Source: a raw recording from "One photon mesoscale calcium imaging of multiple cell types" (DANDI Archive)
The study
The collection holds dual-wavelength widefield calcium imaging of the dorsal cortex of mice with GCaMP6 in one neuron class: excitatory neurons (awake or anaesthetised) or PV, SOM or VIP inhibitory interneurons (awake). It was made so that cortex-wide activity can be compared across brain states and cell types.

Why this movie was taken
It is one of the awake, excitatory-neuron recordings (mouse SLC02); the same animal was also imaged anaesthetised. No stimulus or behaviour is recorded, and the clip was not chosen for its content, so it may be uneventful. Both hemispheres are seen from above, front at the top. Left: 470 nm fluorescence, blood vessels dark. Right: 470 nm dF/F minus 395 nm reference dF/F, each against the pixel's median in this clip, from -1.4% (black) to +4.4% (white); brighter means more calcium. The signal is pooled activity; single cells are not resolved. Excerpt 0 to 59.7 s, 200 frames, each averaging three 10 Hz frames (about 0.3 s). The right panel is smoothed, with dim and saturated pixels damped. No motion or bleaching correction; vessel-shaped changes and flicker outside the brain are residual blood or movement signals. Scale not reliably recorded; the view may be mirrored.

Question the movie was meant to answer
How does pooled excitatory-neuron calcium vary over space and time across the two hemispheres of an awake mouse with no recorded stimulus?

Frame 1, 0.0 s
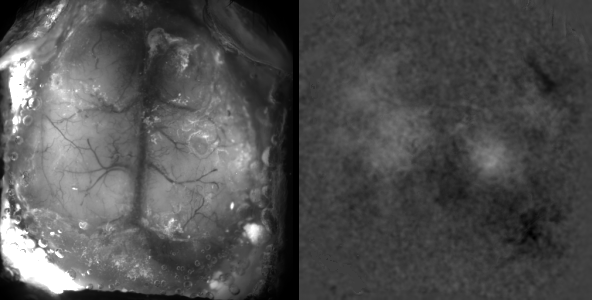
The dorsal cortex of an awake mouse lies exposed in both hemispheres, split by the dark midline sinus and crossed by branching surface vessels, with frontal motor areas at the front, somatosensory areas in the middle and retrosplenial and visual areas behind. Its excitatory neurons express GCaMP6, which brightens when spiking and synaptic input raise calcium. Each pixel pools many cell bodies, dendrites and axons, probably weighted toward upper layers, and the indicator outlasts the spikes. In other widefield studies, matching areas of the two hemispheres rise and fall together, probably partly through callosal connections (PMC6510533), and movement-related activity spreads across the dorsal cortex (PMC8324299). The recording asks how such activity is organised here without a recorded stimulus.

At the start, activity is modest and regional. One hemisphere holds a compact focus, probably in somatosensory or neighbouring parietal cortex, roughly 1.5-2% above its median; the other has a weaker, broader elevation at a similar distance from the midline, reaching further forward. This suggests partly shared bilateral activation of unequal strength. Medial posterior cortex, probably retrosplenial, sits slightly below its median, so its excitatory population is relatively quiet. The dark posterolateral patch and the streak at the anterolateral brain edge could be blood or movement residue.

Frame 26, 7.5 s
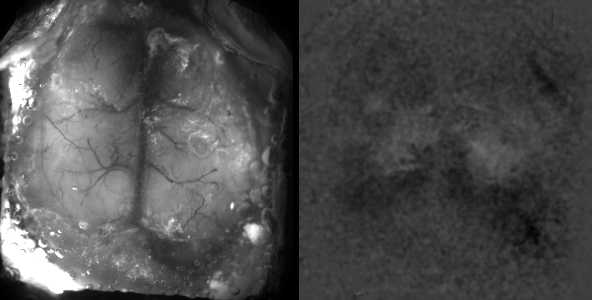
The excitatory networks produce two brief bilateral rises centred on sensorimotor cortex, each followed by a return to a weaker version of the same pattern. The initially lopsided activity becomes a matched pair of parietal-somatosensory foci by 1.2 s. At 2.4-2.7 s these foci are joined by lateral somatosensory and frontal motor territory in both hemispheres, reaching about 1.5%, while medial posterior cortex, probably retrosplenial, stays low. Most of the added signal is gone by 3.6 s. GCaMP6 decays slowly, so the extra firing probably ended soon after the peak.

Posterolateral cortex, probably visual, dips on both sides around 5.1 s. A second, stronger burst then develops between 6.3 and 6.9 s, when both parietal-somatosensory foci and a lateral, probably whisker or face somatosensory, focus in one hemisphere reach roughly 2-2.5%, with a forward extension along the midline. Retrosplenial cortex again stays near its median, and the burst is gone by 7.5 s. A short movement or arousal fluctuation, shared through callosal and thalamic pathways, could explain either event, but behaviour was not recorded. The anterolateral streak and dark posterolateral core persist throughout, favouring slow residual offsets there over neural events.

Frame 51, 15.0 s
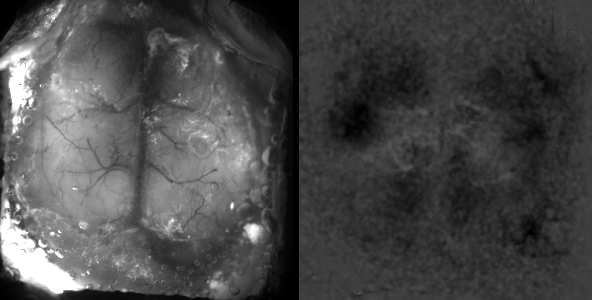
The excitatory networks produce several weak bilateral rises in sensorimotor cortex, then fall below their median in frontal and lateral areas. The first rise appears abruptly at 9.3 s in both hemispheres, at roughly 1.5%, includes lateral somatosensory and frontal motor cortex, and has faded by 10.2 s. A slower rise follows, strongest in one hemisphere's parietal-somatosensory focus at 11.4 s, at about 1.5%. The areas are therefore coupled, but their balance changes between hemispheres, perhaps through shared arousal or movement drive combined with local input.

At 12.0-12.3 s a frontal patch brightens, strongly in one hemisphere and weakly in the other, while medial posterior cortex, probably retrosplenial, dips symmetrically by 12.6 s, so regions do not simply rise and fall together. By 12.9 s the frontal and lateral areas have swung into troughs on both sides. Sensorimotor and retrosplenial cortex then rise as matched pairs at 13.5 s, showing that the two can also act together. By 15.0 s central activity is almost gone, and the frontal and lateral lows are widespread, deepest laterally in one hemisphere. A delayed blood-volume increase may deepen the first frontal trough, but the reference signal has recovered by 15.0 s, so reduced firing is likelier by then.

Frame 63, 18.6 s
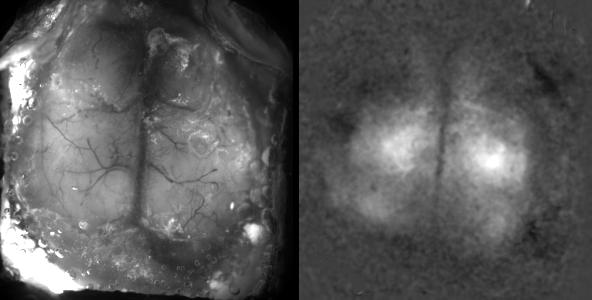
The excitatory networks recover from the trough, make one weak bilateral rise, then fire a much stronger bilateral burst. Lateral and frontal lows lift by about 17.4 s, while paired sensorimotor-parietal activity swells at 16.2-16.8 s, joined weakly by medial posterior, probably retrosplenial, cortex, and subsides. Retrosplenial cortex dips slightly again by 18.0 s.

Between 18.3 and 18.6 s both parietal-somatosensory foci jump, from below 1% to about 3% in one hemisphere and 4% in the other. Posterolateral, probably visual, cortex rises to about 1.5% on both sides and retrosplenial territory to about 1%. Lateral frontal cortex stays near or below its median, so this burst reaches further back than the one at 2.4 s and engages frontal areas less. So rapid and matched a rise favours synchronized firing over slow blood-volume change, and the sinus staying dark argues against a uniform brightening. A movement or arousal shift recruiting both hemispheres through thalamic and callosal pathways is plausible, and tissue beyond the brain edge begins to shift at the same moment, but no behaviour was recorded.

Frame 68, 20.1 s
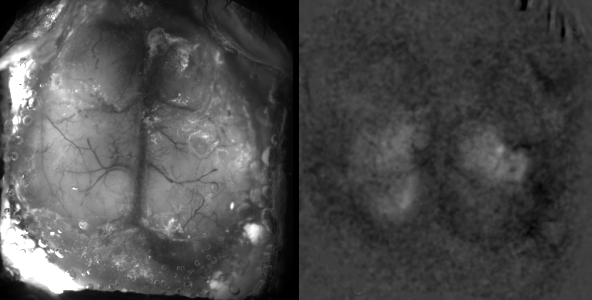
The excitatory networks extend the burst backward, then let it collapse, with a brief second rise in posterior cortex. Parietal-somatosensory activity stays near its peak at 18.9 s while posterior, probably visual, cortex almost doubles in one hemisphere and gains only slightly in the other, so the back of the cortex peaks slightly later, mainly on one side. Retrosplenial territory also peaks at 18.9 s, at about 1.5%, and is back near its median by 19.5 s. Most areas then fall together, and by 20.1 s the paired foci hold only about 1%. That decline over roughly a second fits GCaMP6 decay after firing has dropped. The small remainder is uncertain, because the reference signal has fallen by 2-3% there, as expected when blood volume rises.

At 19.8 s one hemisphere's posteromedial, probably medial visual, cortex brightens again with a sharp medial border, while its counterpart and neighbouring retrosplenial cortex respond weakly; by 20.1 s only a thin medial strip remains. This rebound, as other areas fade, suggests separate local or thalamic drive. Dark lines along vessels also point to residual blood signal. Streaks beyond the brain edge show tissue shifting there, while the cortex itself hardly moves.

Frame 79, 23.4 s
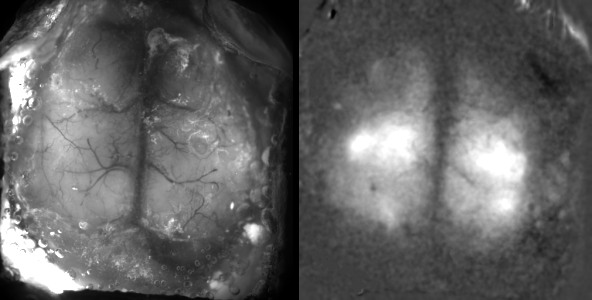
The excitatory networks pass through a quiet interval, rise weakly from the back, then fire the strongest and most widespread bilateral burst so far. The remaining parietal-somatosensory activity fades by 21.3-21.6 s, after posterior cortex dips by about 1% at 21.0 s. A lateral, probably face or whisker somatosensory, patch rises on one side, so local activity continues. At 21.9-22.2 s a pair of medial posterior, probably retrosplenial, patches rises beside the sinus to roughly 1% while the foci are still weak, and by 22.5 s a broad, weak elevation covers sensorimotor, frontal and posterior cortex in both hemispheres. It sags at 22.8 s.

Parietal-somatosensory cortex reaches about 2% by 23.1 s, and by 23.4 s the foci exceed the 4.4% display ceiling on both sides, including a lateral extension in one hemisphere. Visual and retrosplenial territory joins, with a second strong posterolateral focus on one side, and medial frontal cortex rises less. The jump within 0.6 s favours synchronized excitatory firing, probably driven by shared thalamic, callosal and arousal inputs. Tissue beyond the brain edge shifts from 23.1 s, making a movement plausible; the cortex itself barely moves, so motion is unlikely to create the regional pattern.

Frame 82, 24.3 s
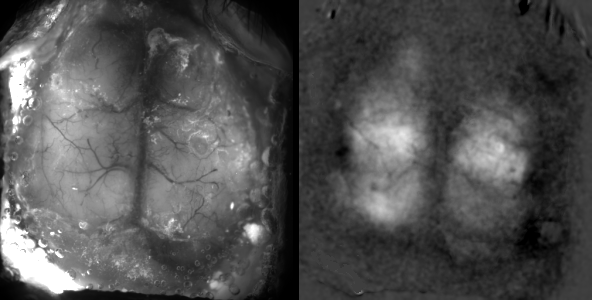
The excitatory networks hold the burst at its peak for about 0.3-0.6 s, then wind it down unevenly, with posterior cortex shutting off much earlier on one side. Both parietal-somatosensory foci still exceed the display ceiling at 23.7 s, shrink to small cores by 24.0 s and hold roughly 3-3.5% at 24.3 s. The lateral somatosensory focus in one hemisphere fades earlier than its medial neighbour, and medial frontal cortex is back near its median by 24.0 s.

Posterior, probably visual, cortex was active on both sides at the peak. The stronger posterolateral focus falls from about 4% at 23.7 s to 0.5% at 24.3 s, whereas the opposite side rises slightly, to about 3.3%, at 24.0 s and still holds about 2.7%. Indicator decay alone would not make matching areas separate so fast, so each side probably receives a partly separate local or thalamic drive within a shared bilateral event.

By 24.3 s uncorrected GCaMP fluorescence at the foci is already slightly below its median, and the remaining excess comes from a reference signal that has dropped by nearly 4%. Lateral margins darken and vessels stand out too. A large blood-volume increase is therefore under way, and how much firing persists is uncertain.

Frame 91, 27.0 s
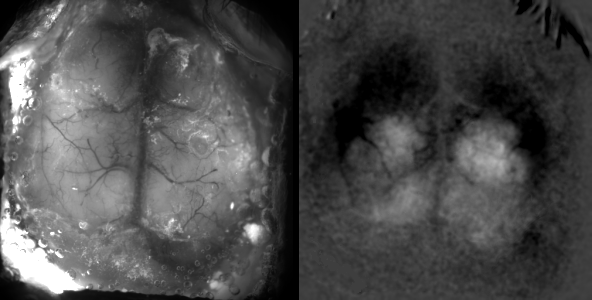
The excitatory networks re-ignite instead of finishing their shutdown, and a further rise recruits posterior cortex before the episode wanes. Lateral somatosensory and frontal cortex brightens first, at 24.6 s, mainly in one hemisphere; by 24.9 s both parietal-somatosensory foci climb again to about 4%, and by 25.2 s the frontal part is gone. The decline at 24.3 s was therefore a pause.

The paired foci remain clear through 26.7 s, but this is a less certain sign of continued firing than it looks: uncorrected GCaMP fluorescence there is mostly below its median while the reference falls by 3-5%. Haemoglobin absorbs 395 nm light more strongly than 470 nm light, so subtraction may exaggerate calcium when blood volume rises this much. At 26.4-26.7 s retrosplenial and visual cortex rises on both sides to roughly 2-2.5%; uncorrected fluorescence rises too, so this late recruitment is more secure. Frontal and lateral troughs deepen around the foci, with a large blood signal laterally.

Both edges of the sinus and its tributaries brighten at 26.4 s. The sinus narrows by about 4% with almost no sideways shift, which fits brief vein narrowing rather than neural firing. By 27.0 s posterior activity has dropped and the foci are weaker and unequal.

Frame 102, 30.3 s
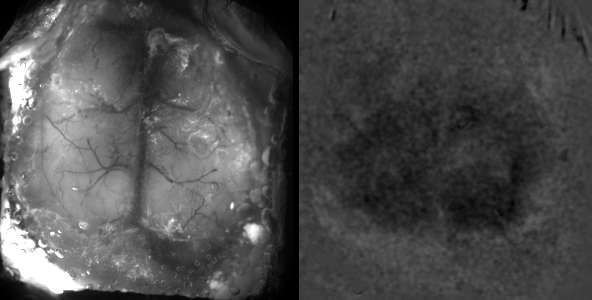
The excitatory networks end the long sensorimotor episode, and activity passes to medial posterior cortex before the dorsal cortex quiets. At 27.6 s visual territory has dropped back while both parietal-somatosensory foci still stand out at about 1%, although a large blood signal remains beneath them. The foci fade by 28.2 s as central and frontal cortex beside the midline sinus falls to a bilateral trough of about 1%, through reduced firing, residual blood signal or both. The sinus looks bright only relative to this trough, which does not indicate firing.

At 28.8 s retrosplenial and adjoining medial visual cortex jumps on both sides, to roughly 2% in the stronger hemisphere, while the former foci are weak. Uncorrected GCaMP fluorescence jumps as well, supporting real firing. In other widefield recordings retrosplenial and sensorimotor areas separate into different components whose balance changes with brain state (PMC11116703); a shift in arousal or movement state could do this here. The rise is weak and one-sided at 29.1 s, then paired again at 29.4-29.7 s, suggesting a small second input. By 30.3 s central and posterior cortex sits slightly below median, while frontal cortex has recovered.

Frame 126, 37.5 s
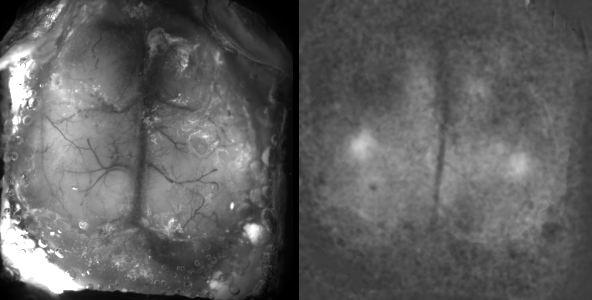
The excitatory networks spend about seven seconds in a quiet state, with activity mostly in the back of the cortex, then fire a new bilateral burst. Sensorimotor cortex stays mostly below its median, with partial relief at 32.7, 34.2 and 36.3 s and a renewed dip at 36.6-36.9 s. So the low state is broken by brief weak rises rather than recovering smoothly, which suggests low but fluctuating firing. Lingering blood signal may contribute.

Medial posterior, probably retrosplenial, cortex rises as a pair flanking the sinus at 33.3 s and again at 35.1 s, roughly 1% above median, while sensorimotor cortex is still low. This again supports partly separate control of the two regions. By 36.3 s that pair has faded and posterolateral, probably visual, cortex is raised, more clearly on one side.

Between 37.2 and 37.5 s compact foci jump to about 3% in both hemispheres, with broader parietal, medial and posterior activity at 1-2% and a weaker medial frontal contribution. These foci lie well lateral of the cores of the 18.6 and 23.4 s bursts, probably in whisker somatosensory cortex, so the pathway recruited has changed. The sinus stays dark, favouring neural recruitment, and tissue beyond the brain edge is still at this onset, so no movement sign accompanies it.

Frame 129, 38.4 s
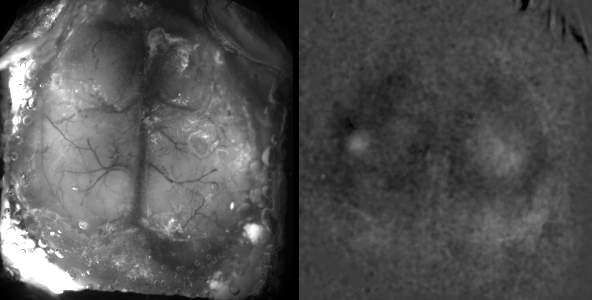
The excitatory networks narrow the bilateral burst to its lateral somatosensory cores, then let the surrounding cortex fall. The two hemispheres wind down differently: one lateral focus stays compact and weakens from about 3% to 1%, while the other holds nearly 3% through 37.8 s and then fades. On that second side the parietal-somatosensory cortex just medial to the focus stays at roughly 1.5% through 38.1 s, so the active territory looks broader as its core weakens. This slower medial decline fits continued local or callosal input there, though indicator decay from a wider activation could contribute.

Between 38.1 and 38.4 s central cortex drops by about 1%, to slightly below its median in one hemisphere, and medial frontal activity disappears with it, while posterolateral, probably visual, cortex on the opposite side stays weakly raised. Both foci then hold only about 1%. Uncorrected fluorescence falls at the same moment, so calcium probably drops, with blood-volume signal added. Tissue beyond the brain edge shifts at 38.1 s, making a movement plausible, but the cortex itself hardly moves. The sinus loses contrast mainly because its surroundings fall.

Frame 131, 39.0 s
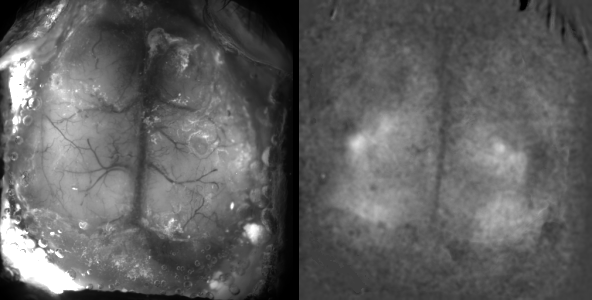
The excitatory networks re-ignite before the burst has fully ended, weakly in sensorimotor cortex and then abruptly across the back of both hemispheres. At 38.7 s the compact lateral somatosensory focus gains a dim extension medially and forward and the opposite core brightens, while the cortex around both stays low. By 39.0 s these foci reach roughly 2.5-3.3%, and posterolateral, probably visual, cortex climbs to about 2% on both sides. Medial cortex along the sinus rises too, with only a modest frontal contribution.

The decline at 38.4 s was therefore a pause, like that at 24.3 s. The small sensorimotor lead suggests that a local restart is followed by a broader shared thalamic, callosal or arousal drive, although most areas jump together between 38.7 and 39.0 s. Streaks beyond the brain edge flip bright at 38.7 s and dark again at 39.0 s, so tissue there moves and a body or facial movement is plausible. The cortex itself hardly shifts, so the paired regional foci and the sinus remaining dark favour neural firing.

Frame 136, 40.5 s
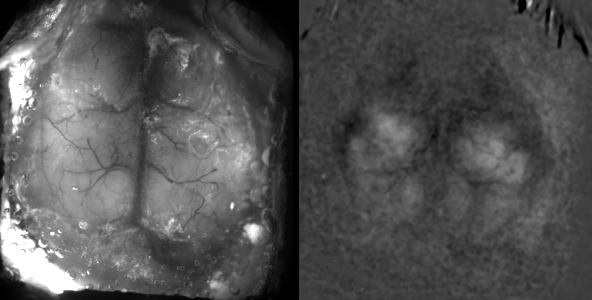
The excitatory networks ease, then push up the re-ignited burst once more at 39.6 s before it contracts to paired parietal-somatosensory foci. At 39.3 s most areas sag. In one hemisphere the lateral core fades while a neighbour further forward and medial holds about 2.8%, so the peak moves toward the midline because the two populations decline at different rates. Posterolateral, probably visual, cortex weakens more on that side. At 39.6 s parietal, visual and retrosplenial cortex rises again in both hemispheres, to about 3% at the strongest focus; this rebound cannot be indicator decay. By 39.9 s visual cortex falls faster than retrosplenial territory beside the sinus, which therefore stands out.

Anterolateral troughs appear from 39.3 s and deepen by 39.9 s while the foci remain active, through reduced firing, blood-volume signal or both. By 40.5 s posterior cortex is near its median and the foci hold roughly 1.5%. Uncorrected fluorescence at the foci is already below its median, and the reference has dropped by 2-3%, so any persisting firing is uncertain. Dark lines along the sinus tributaries then emerge, also favouring a blood-volume increase in the final drop.

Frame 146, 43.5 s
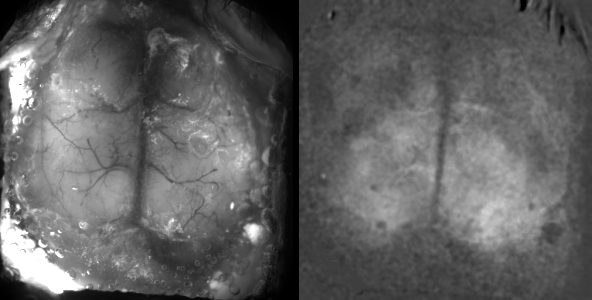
The excitatory networks rebound once more in sensorimotor cortex, run down, then fire a burst of a different shape, weighted toward the back of both hemispheres. By 41.1 s most of the dorsal cortex, including frontal areas, rises around the parietal-somatosensory foci, which stay clear through 42.0 s. They then fade unequally as frontal and anterolateral cortex falls, through reduced firing, residual blood signal or both.

At 42.9 s, with one focus almost gone, a pair of medial posterior, probably retrosplenial, patches rises beside the sinus, stronger on one side, and reaches about 2% there by 43.2 s. This resembles the handover at 28.8 s, but here a widespread rise follows. By 43.5 s posterolateral, probably visual, cortex leads at roughly 3% in one hemisphere and 2% in the other, and the somatosensory foci merge into a broad elevation. Shared thalamic or arousal drive probably favours posterior areas this time. The sinus stays dark, but some tributaries brighten and the reference signal rises too, so a brief fall in blood volume may accompany the burst.

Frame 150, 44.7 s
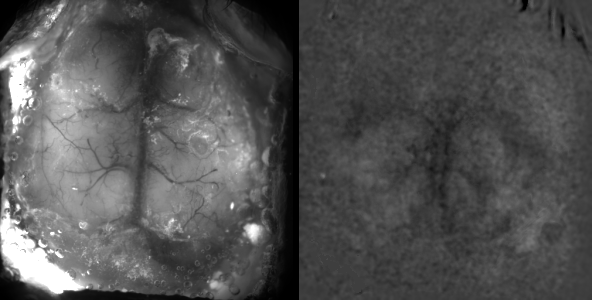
The excitatory networks hold the posterior-weighted burst for about 0.6 s, with medial posterior cortex peaking last, then shut down. At 43.8-44.1 s visual and parietal-somatosensory territory remains broadly raised in both hemispheres, easing by only a few tenths of a percent. By 44.1 s a sharply bounded pair of patches beside the sinus, probably retrosplenial, stands out, reaching roughly 2.5% on the stronger side. It gains slightly as neighbours ease, which indicator decay would not produce, so these neurons were probably still being recruited. The gain is modest and depends partly on the blood correction. Retrosplenial cortex was thus active both before and near the end of this burst, perhaps through separate inputs.

The collapse comes next: by 44.4 s the patches fade with everything else, and by 44.7 s most cortex is near its median, leaving a small posterolateral patch on one side. Falling calcium probably dominates, but the reference also drops and the sinus and adjoining tributaries dip below their median, so a delayed blood-volume increase likely deepens the midline drop.

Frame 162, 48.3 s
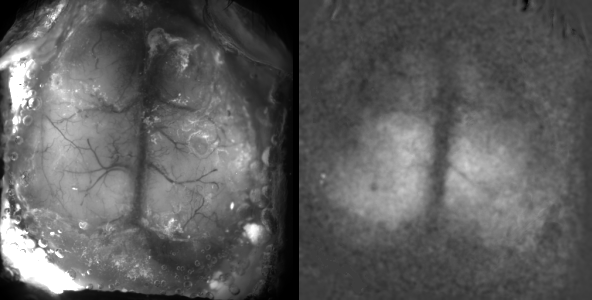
The excitatory networks spend about three seconds in a quiet state with the usual regional balance reversed, then fire a broad, posterior-weighted bilateral burst. Central cortex falls straight into its deepest trough at 45.0 s. At 45.3-45.9 s lateral, probably face or whisker somatosensory, and frontal motor patches rise to nearly 1%, the lateral one more clearly in one hemisphere, and a weak retrosplenial pair appears at 45.6 s, while parietal-somatosensory cortex stays low. The lateral patch is gone during a second, shallower central dip at 47.1 s, but frontal cortex stays slightly raised until the next burst. The sinus is about 2% wider from 45.0 s and both its edges darken, so blood volume probably adds to reduced firing in making the trough.

Between 48.0 and 48.3 s parietal-somatosensory, visual and retrosplenial territory jumps to roughly 2-3% on both sides, reaching the sinus edge, whereas frontal cortex does not rise. Unlike the bursts with compact foci, this one fills medial and posterior cortex almost evenly, so a shared thalamic or arousal drive probably recruits these areas together. Tissue beyond the brain edge shifts at the same moment, making a movement plausible; the dark sinus still favours neural firing.

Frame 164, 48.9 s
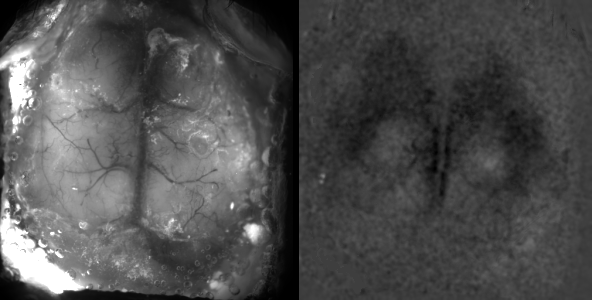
The excitatory networks end the broad burst within about 0.6 s, leaving weak parietal-somatosensory cores. By 48.6 s visual territory has lost most of its signal, while parietal-somatosensory cortex and a medial posterior strip, clearer in one hemisphere, hold roughly 1-1.5%. By 48.9 s the strip is near its median, and only paired foci remain slightly raised. The burst that filled these areas almost evenly therefore drains unevenly. The sensorimotor populations may keep firing a little longer, but the remainder is small and the reference has dropped by about 2% there, so correction could also leave it.

Frontal and anterolateral cortex drops below its median by 48.6 s and forms troughs on both sides by 48.9 s. Because these areas had barely joined the burst, indicator decay alone cannot explain them; reduced ongoing firing, a blood-volume increase or both are likelier. The edges of the sinus and nearby small vessels darken while the sinus centre stays near its median, and the sinus remains wider than earlier in the clip, so venous blood probably contributes. Tissue beyond the brain edge shifts back only partly, and the cortex itself hardly moves.

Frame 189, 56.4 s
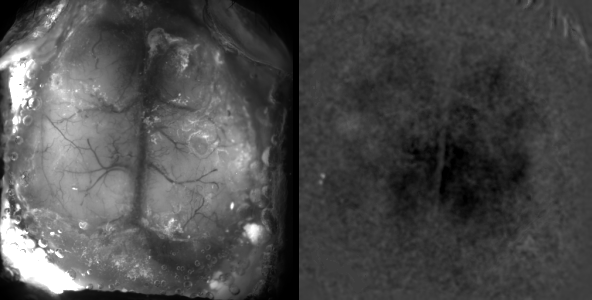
The excitatory networks drop into a deep cortex-wide trough, then settle into a long quiet spell with no burst. At 49.2-49.5 s the parietal-somatosensory cores vanish and nearly the whole dorsal cortex of both hemispheres falls 0.5-1.5% below median. The reference falls by up to about 2% at the same time, so a blood-volume increase follows the 48.3 s burst, while the corrected drop suggests that firing is low as well. Frontal cortex recovers by about 50 s and central cortex more slowly, and medial posterior, probably retrosplenial, cortex stays low, with a further dip at 52.5 s.

At 53.7-54.0 s lateral, probably face or whisker somatosensory, and frontal cortex rises weakly, more clearly in one hemisphere, showing that local input continues. By 55.2 s these areas fall into a trough of about 1% on both sides. The reference hardly changes there, so lower firing explains this trough better than blood volume does. By 56.4 s they partly recover with a faint lateral patch, while posterior cortex remains low, more deeply in the opposite hemisphere. Tissue beyond the brain edge drifts only slowly, so the quiet spell shows no abrupt movement.

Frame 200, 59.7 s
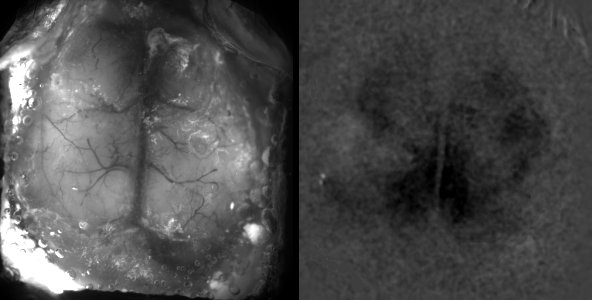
The excitatory networks stay in the quiet state to the end of the clip, with only weak local activity and no new burst. At 57.0 s posterolateral, probably visual, cortex rises by about 0.7% in one hemisphere and barely in the other. By 57.6 s this is gone and a sharply bounded pair of troughs, probably retrosplenial, flanks the sinus, together with a deep lateral, probably somatosensory, trough on one side. Lateral and frontal cortex is low on both sides by 58.2 s. Retrosplenial territory then partly recovers while the frontal and lateral lows persist through 59.1 s; by 59.7 s these ease, mainly in one hemisphere, as retrosplenial cortex deepens again.

This alternation again suggests partly separate control of the two regions. The area-shaped borders and a nearly steady lateral reference signal favour reduced firing there; beneath the retrosplenial trough the reference has slowly sunk by about 1%, so some blood signal is likely. Low here means below each area's median, not silent. Across the minute, paired sensorimotor and posterior bursts, varying in spread and balance, alternate with quiet spells.

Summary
Excitatory neurons across both hemispheres fire together in brief bursts separated by quieter spells. GCaMP6 reports their pooled calcium, and shared thalamic, callosal and arousal inputs probably provide the coupling. Small sensorimotor bursts at 2.4, 6.9 and 9.3 s were followed by weaker rises to 13.5 s. Stronger bursts came at 18.6-18.9 s and 23.4 s, the latter exceeding the 4.4% display ceiling in parietal-somatosensory cortex and recruiting visual and retrosplenial territory. That episode paused, rose again at 24.6-24.9 s, recruited posterior cortex once more at 26.7 s and ended by about 28 s. After a quieter spell, bursts returned at 37.5 s with more lateral foci, then at 39.0, 43.5 and 48.3 s, the last two weighted toward the back. A cortex-wide trough followed at 49.2-49.5 s, and the cortex then stayed quiet with weak local rises, ending with retrosplenial, frontal and lateral areas below their medians. Large blood-volume signals followed the main bursts. No behaviour was recorded, so the cause of each burst is unknown.

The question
The movie answers this partly. Excitatory calcium varies mainly as paired regional activity: signals from the two hemispheres correlate at about 0.97 in parietal-somatosensory and retrosplenial cortex, and 0.8-0.9 in lateral, frontal and visual cortex, but strength and timing still differ between sides, as at 0.0, 11.4 and 24.3 s. Strong left-right symmetry in somatosensory and medial areas is also known from other awake mice (PMC6510533). Parietal or lateral somatosensory cortex is strongest in most bursts; visual and retrosplenial recruitment varies, and frontal cortex usually joins weakly. Most large bursts rise across areas within 0.3-0.6 s, too fast to order most areas at this sampling. They are irregular, seconds apart, with quieter states such as 31-37 and 50-60 s between them. The cortex itself moves very little, so motion does not explain the pattern, but late burst phases and some troughs are uncertain because blood signals remain. One minute from one mouse, without behaviour or anatomical registration, cannot establish causes, exact areas or how typical this is.

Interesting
1. Retrosplenial cortex often departs from sensorimotor cortex: it rises before a burst (21.9-22.2 s), as the foci fade (28.8 s) and during sensorimotor quiet (33.3 and 35.1 s). This could mean separate control by internal state. Confidence is moderate. Test with longer recordings, pupil and movement tracking, and lagged correlations after scaled haemodynamic correction.

2. Bursts pause and restart within about a second (24.3-24.9 s and 38.4-39.0 s), and posterior activity can end on one side first: between 23.7 and 24.3 s it falls from about 4% to 0.5% in one hemisphere while the other holds about 2.7%. Separate inputs to each side may act within a shared event. Confidence is moderate. Test with faster imaging, bilateral electrophysiology and callosal silencing.

3. Blood and calcium are hard to separate after strong bursts. From 24.3 s the bright foci stand above median mainly because the 395 nm reference fell by 3-5% while GCaMP fluorescence was itself near or below median, so sustained firing may be overestimated. In contrast, the frontal and lateral troughs at 55.2 and 58.2 s occur with little reference change and may be real drops in firing, through inhibition or withdrawn drive. Confidence is moderate for the first and low for the cause of the second. Test with GFP-control mice, simultaneous reflectance imaging, a fitted reference scale and recordings from interneurons in the same areas.

